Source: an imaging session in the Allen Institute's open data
# Visual cortex keeps responding while a mouse appears to sleep

Forty-eight minutes into an experiment on visual prediction, this mouse seems to have fallen asleep with its eye partly open. Its visual cortex rocked in large slow waves. Then, for about a minute, the waves subsided, the eye began to jerk, and one neuron in twenty broke into bursts while most of the others grew quieter. The minute ended with a twitch of the body and a widening pupil. It looks like a bout of rapid eye movement (REM) sleep.

The screen kept flashing stripes throughout, and the neurons tuned to those stripes answered about as strongly as they did after the mouse woke. The rest of the session makes the same point less dramatically. Which depths of cortex were active, and how far the network fell quiet between stimuli, varied with the animal's state, yet the cells' report of the screen stayed largely intact. Broken predictions, the intended subject of the experiment, left a much smaller mark.

## The circuit and the experiment

Primary visual cortex (V1) receives the eye's signals through the thalamus and passes them to higher areas, including its neighbour, the lateromedial area (LM). Many cells in both prefer stripes of one orientation or direction of drift. Both areas also receive signals about arousal and movement.

The mouse was a 16-week-old male whose neurons, excitatory and inhibitory alike, made a fast calcium indicator concentrated in the cell body. A two-photon microscope followed 875 cells in V1 and 995 in LM for 74 minutes, about 9.5 times a second. Each area was sampled at four depths, near 60, 190, 290 and 390 µm. Activity is given as ΔF/F, the percentage rise in a cell's fluorescence above its baseline. Stimulus-specific activity began within about 0.1 s of each stimulus.

The head-fixed mouse had no task and ran on its wheel only 4% of the time. For 28 minutes it saw a loop of four drifting gratings (90°, 45°, 0°, 45°) and a grey pause, each lasting 0.27 s. On 140 of the 1,248 cycles, the third grating was replaced. Other blocks showed 14 directions in random order, or a single grating at irregular intervals. The apparent sleep fell in that monotonous single-grating block. Further stimuli, not described here, filled the final 22 minutes.

## Slow waves give way to a REM-like minute

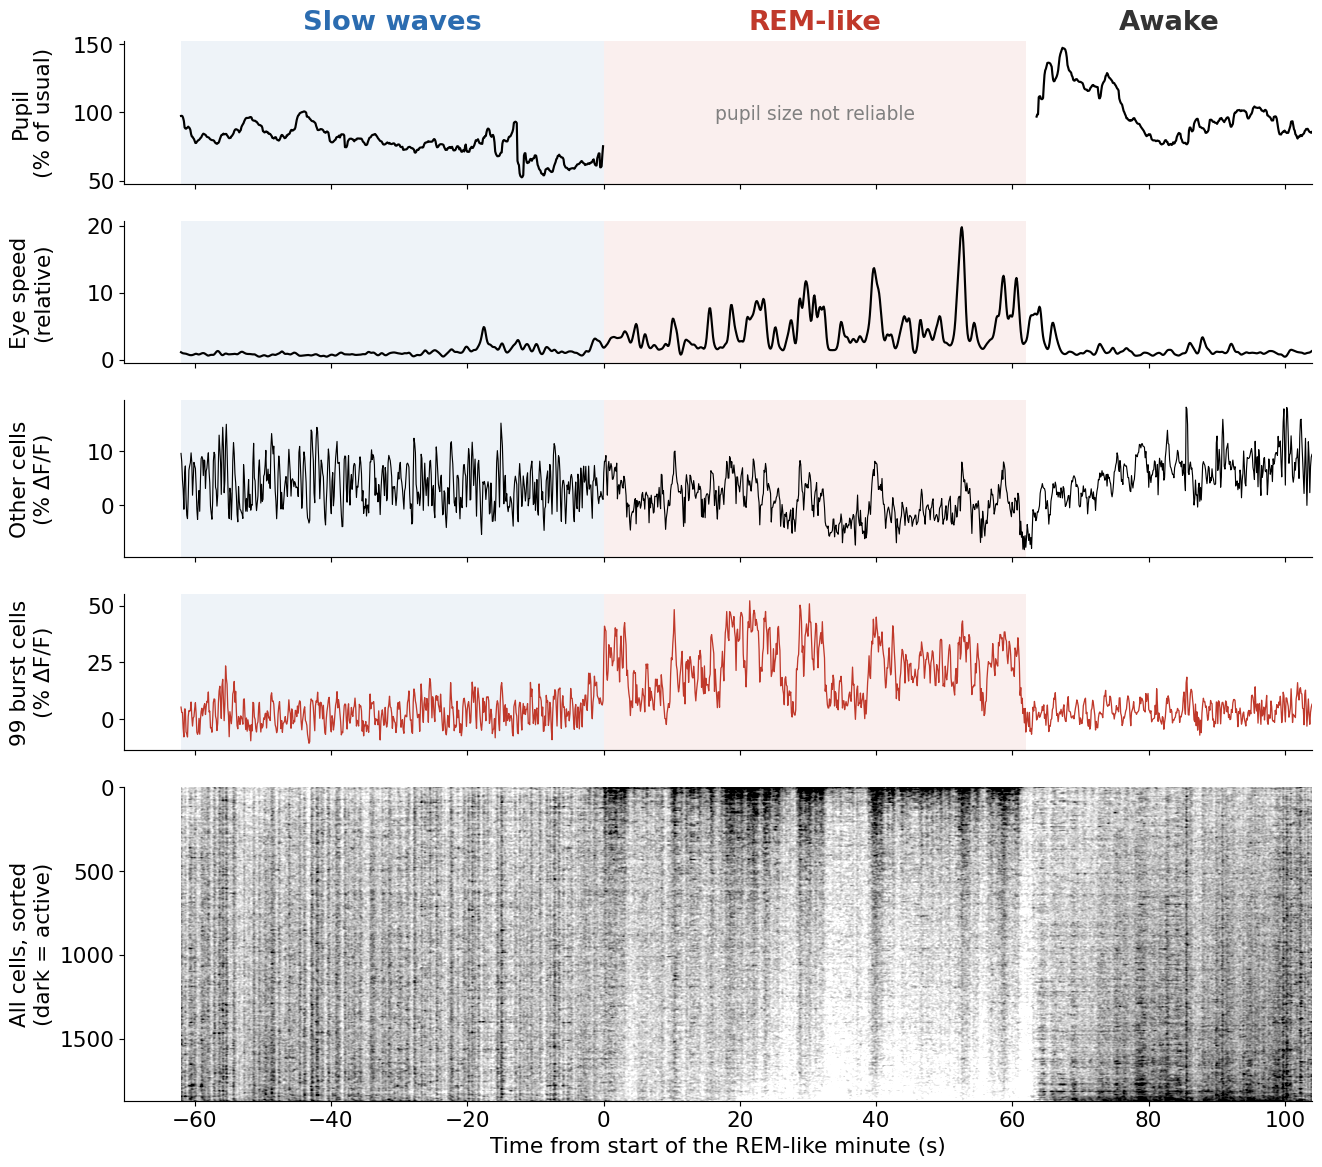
In the minute before the episode, the wheel was still, the lid had drooped to two thirds of its usual opening, and the pupil had narrowed to about 80% of its usual diameter. The population rose and fell together at 0.5 to 2.5 cycles per second. These swings were among the largest of the session, 1.8 times their size after waking. The gratings explained about a quarter of their variance.

The swings then halved, and stayed small for 62 seconds. The eye, which had begun to slide from its resting position, moved in flurries, with the lid twitching. Three quarters of the cells dimmed. In 350 cells the fall exceeded half a standard deviation of the cell's own activity, and no other minute of the session lowered more than 157 cells that far. Finally the wheel jolted, the eye swung back, and the pupil opened to almost 150% of its usual diameter.

Other work shows that head-fixed mice often fall asleep during imaging and can do so with open eyes (Turner et al., 2020, eLife). Excitatory cells in upper cortex are less active in REM sleep than in slow-wave sleep, while one class of inhibitory cell, the parvalbumin neuron, is more active (Niethard et al., 2021, Journal of Neuroscience). The order of events here fits slow-wave sleep, REM sleep and waking, and stronger inhibition could explain the dimming. No brain or muscle electrodes were in place, however, so "REM-like" is as far as the evidence goes.

Some of the dimming may also be optical. Sleep dilates cortical blood vessels, which can absorb light and shift the tissue. The cells' changes did partly resemble those that accompanied the session's slow drift in focus (correlation 0.36 in magnitude). Brief calcium transients, which are less sensitive to such shifts, fell by two thirds in the 350 most suppressed cells, and by about a fifth across all cells outside the bursting group described next.

## One cell in twenty bursts with the eye movements

Against this quiet background, 99 cells rose by more than half a standard deviation. A typical minute elsewhere had four such cells, although rare minutes had as many or more. These burst cells produced three times their usual rate of calcium transients, so they were firing and had not simply moved into focus. They were scattered through all eight planes, making up 7.5% of the cells in LM and 2.7% in the less clearly imaged V1. Membership was consistent: of the cells raised in the first half of the episode, 86% were still raised in the second, against 14% of other cells.

The group fired in bouts lasting up to eight seconds, and its V1 and LM members rose and fell together (correlation 0.81). The rest of the population lifted with each bout by about a quarter as much, and was just as closely matched between areas. The bouts coincided with eye movements (0.61), eyelid twitches (0.64) and tiny movements of the wheel (0.45). When the eye record was shifted in time, its match stayed below 0.3. Bursting stopped abruptly about two seconds before the mouse stirred.

A moving eye sweeps images across the retina, which might drive cells in the ordinary way. That explanation fits poorly. The link to eye movement was just as strong in the brief grey gaps between gratings (0.67), and it almost vanished after waking (0.10), although the eye then moved less.

During the earlier sequence block, these cells were hardly more correlated with each other than average pairs were. They did lean towards liking locomotion: running clearly raised 39% of them, against 14% of other cells. The group therefore seems to be assembled by the state, partly from cells that also respond when the waking animal moves.

In REM sleep the brainstem produces volleys called pontine waves, which accompany eye movements and muscle twitches (Schott et al., 2023, Nature Communications). A shared drive of that kind would explain why two cortical areas, the eye and the body all became active at once. That source is a guess, as is the possibility that some burst cells are inhibitory neurons quieting their neighbours.

## The grating still gets through

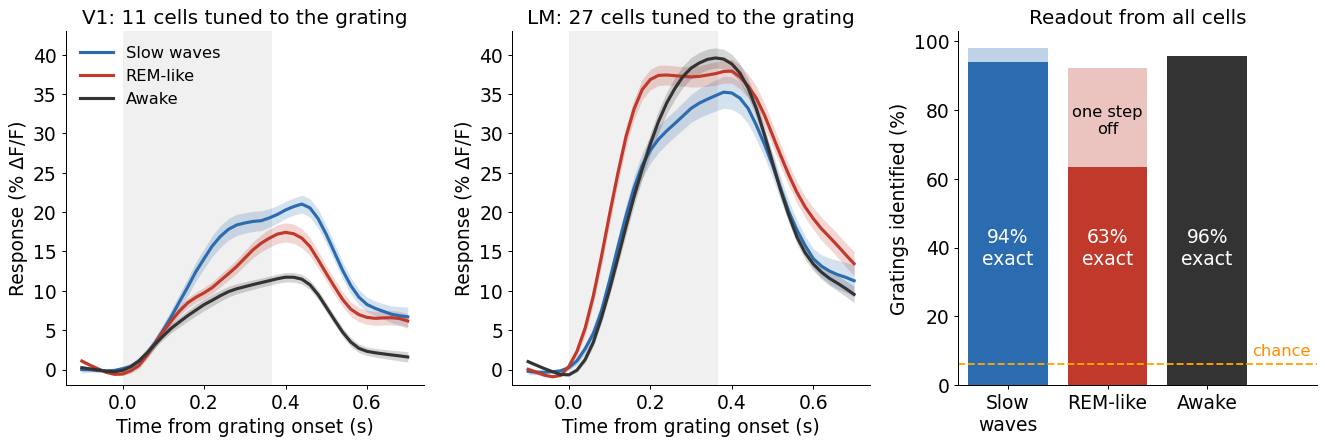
Thirty-eight cells had shown a strong preference for the 0° grating in earlier blocks, and this was the grating on screen during the episode. The 27 in LM responded with 33% ΔF/F during the slow waves, 37% during the REM-like minute and 37% after waking. The 11 in V1 responded with 19%, 15% and 11%. Much of V1's excess during the slow waves was unselective: each grating then lifted the other V1 cells by about 4 percentage points, and after waking not at all. Responses were not measurably weaker when they coincided with a burst.

The population also still indicated which stimulus it was, though only this one direction was tested. A readout built from earlier blocks, choosing among 16 stimuli, named the right one on 46 of 49 presentations during the slow waves and 128 of 134 after waking. In the REM-like minute it was right on 33 of 52. Fifteen of the 19 errors named the neighbouring direction, only 22.5° away. None of 43 blank trials across the block was mistaken for the grating.

The representation was thus altered but recognisable. Across all cells, the response pattern in the slow-wave and REM-like minutes correlated about 0.55 with the waking pattern, compared with 0.80 for the start of the same block. The displaced eye, the shift in focus and the bursts could each contribute.

Neurons in the human temporal lobe likewise keep responding selectively to sounds during sleep, while signs of feedback weaken (Hayat et al., 2022, Nature Neuroscience). Here the path from the retina to two visual areas remained open. If this mouse was disconnected from its surroundings, the cause may have lain beyond LM or in feedback to these areas. Nothing here shows that it perceived the stripes.

## Upper and lower cortex follow arousal in opposite directions

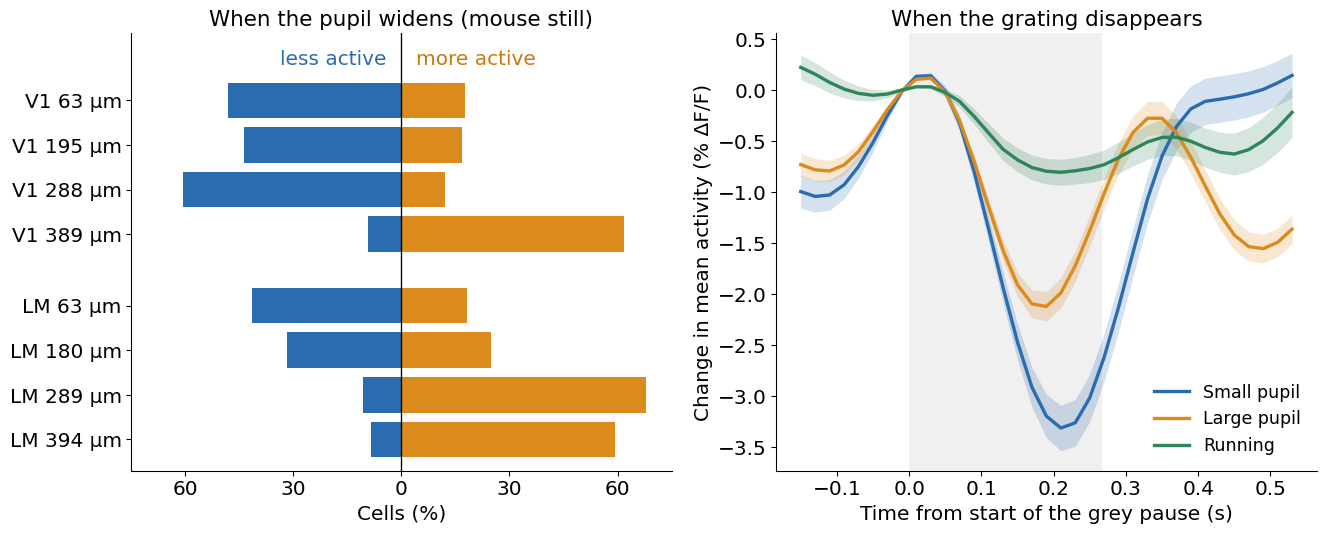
Milder changes of state ran through the whole session. The repeating loop exposed them well, because the stimulus stayed the same while the pupil widened and narrowed. With the mouse still, a wider pupil went with lower activity in 43% of the shallowest cells and higher activity in 18%. At the deepest level the balance reversed: 60% rose and 9% fell. Chance would give about 2.5% in each direction.

The reversal came between 288 and 389 µm in V1, and between 180 and 289 µm in LM. These depths are nominal, so the difference may only reflect where the layers lay under each field. Each cell's relation to the pupil was consistent between halves of the block (correlation 0.86). The split survived allowance for eye position, eyelid opening and elapsed time. It shrank but kept its sign in estimates of firing and after allowance for the glow of surrounding tissue. The deep rise was mostly a lift in sustained brightness, which may mean steadier firing but could be partly optical.

This division organised the cells' shared variability. From one cycle to the next, two patterns dominated. One moved nearly all cells together and carried 11% of the variance. The other was a seesaw between upper and lower cells, which carried 8% and followed the pupil (correlation 0.67). Independent cells would give no pattern above 1%.

As a result, depth could matter more than area. The deepest V1 cells were more correlated with the deepest LM cells (0.16 for the average pair) than with the upper cells directly above them (0.10). Fifty randomly chosen cells predicted 27% of the variance in pupil size at held-out times, and all 1,870 predicted only 36%, as expected if many cells carry copies of one broad signal.

A plausible mechanism is that arousal-related transmitters such as acetylcholine and noradrenaline sustain firing in deep cells, while suppressing the synchronous surges that recruit upper cells in a drowsy animal. Neither transmitter was measured.

## A grey screen briefly hushes the network, expected or not

Whenever the loop reached its grey pause, activity fell in 80% of cells, reaching a trough about 0.2 s later. The depth of the trough depended on state, as the right panel above shows. Mean ΔF/F dropped by 3.0 percentage points when the pupil was small, 1.8 when it was large and 0.8 during running. For scale, the mean level during the loop was 3.6%.

Grey was not essential. In a random stream of gratings, activity fell by 2.4 points during a blank, by 1.5 when a grating merely repeated, and not at all when its direction changed. A drowsy cortex therefore seems to depend on fresh input to hold its activity up, while an aroused cortex has other support. Visual stimuli are known to set off slow rhythms of 3 to 5 cycles per second in mouse V1 (Einstein et al., 2017, Journal of Neuroscience). The trough could be the first silent phase of such a rhythm, though imaging at this speed cannot establish that.

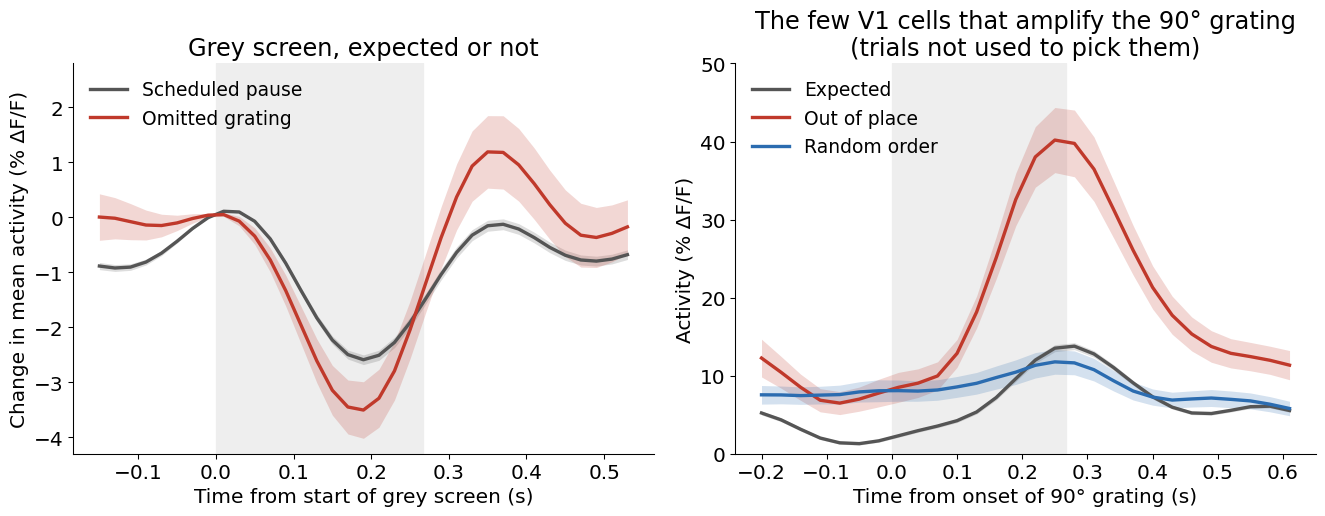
The loop allowed a close test of expectation, because both the scheduled pause and the 35 surprise omissions followed a 45° grating. The network treated them much alike. Activity fell by 2.3 points in the pause and by 2.9 ± 0.5 in an omission, a difference within noise. At most 1% of cells were more active during an omission than during the pause, at or barely above chance.

Nor did the cortex fill in the missing item. Cells preferring the 0° grating reached 10.2% ΔF/F when it appeared and 1.9% when it was withheld, no more than during blanks in a random stream. The rebound after an omission was marginally larger than after the pause. A different grating followed in each case, so a late error signal is neither shown nor excluded.

## A few cells, mostly in V1, amplify an out-of-place grating

On 35 cycles the 90° grating, which normally opened the loop, appeared again in third place. V1 cells that preferred it were 44% more active than when it came at its usual time, and the corresponding LM cells differed by only 1%. The usual grating, however, started from the trough of the grey pause. Measured from their starting levels, the two V1 responses were alike. The misplaced grating also evoked only 10% more activity in these cells than the same grating in random order, a difference within noise.

A small minority did stand out. Twenty-one V1 cells and five LM cells answered the misplaced grating more strongly than both the expected and the random one, where chance would give up to two cells in all. On trials not used to pick them, such V1 cells reached 32% ΔF/F, against 11% for the expected grating and 10% for the random one, as the right panel above shows. Ten lay at 195 µm and eleven at 288 µm, mostly in one brightly imaged patch.

This is the pattern expected of a response to violated expectation, and enhanced responses to unexpected orientations are known in mouse V1 (Tang et al., 2023, Nature Communications). Here it was clear in only about 2% of V1 cells, which may amplify input that the recent sequence did not predict.

The misplaced grating followed another 90° grating by half a second, so facilitation could also explain it, although the effect persisted in estimates of firing that discount lingering calcium. The random stream also came later in the session. No violation reliably widened the pupil.

A different substitution, logged as a stripeless change in the brightness of the whole screen, favoured the other area. Of the 149 cells it excited, 130 were in LM. It had no matching control and may simply reveal a sensory preference.

## Preferences hold while responses grow

A small sample of cells was enough to tell the 14 directions apart on single held-out trials, where chance is 7%. Twenty random cells gave 26% correct in V1 and 40% in LM. One hundred gave 62% and 83%, and four hundred gave 86% and 98%. Much of LM's lead probably reflects its clearer images: with 50 cells matched for signal quality, V1 scored 50% and LM 47%. Accuracy was no worse when the pupil was small.

The same random series of gratings was shown twice, 34 minutes apart. Of 930 cells tuned on both occasions, 84% kept their preferred orientation to within 22.5°, against 40% for unrelated cells. Tuning curves did change a little, correlating 0.67 between the blocks compared with 0.76 and 0.84 within them.

The larger change was in strength. The tuned part of the response grew by 48% in V1 and 22% in LM, while trial-to-trial noise grew by about 17%. The share of tuned cells in V1 rose from 53% to 71%. Responses also showed little or no fading over the 1,248 cycles of the loop.

This growth included directions that never appeared in the loop, so learning of the sequence is an unlikely sole cause. The pupil was about the same size in both blocks, but the eyelid was lower in the second, and the focus drifted by 4 to 10 µm over the session. Growth ranged from almost nothing to about 90% between planes, so changing optics is a candidate alongside deepening drowsiness.

## What this session suggests

These are observations from one mouse, and the sleep-like episode happened once. They suggest a cortex in which the thalamic input keeps tuned cells reporting the screen, while the animal's state reorganises the activity around them. Arousal shifts that activity towards deeper cells, drowsiness lets it collapse between stimuli, and a REM-like state concentrates it in a small bursting group. Clear visual responses in V1 and LM are therefore weak evidence that an animal is awake.

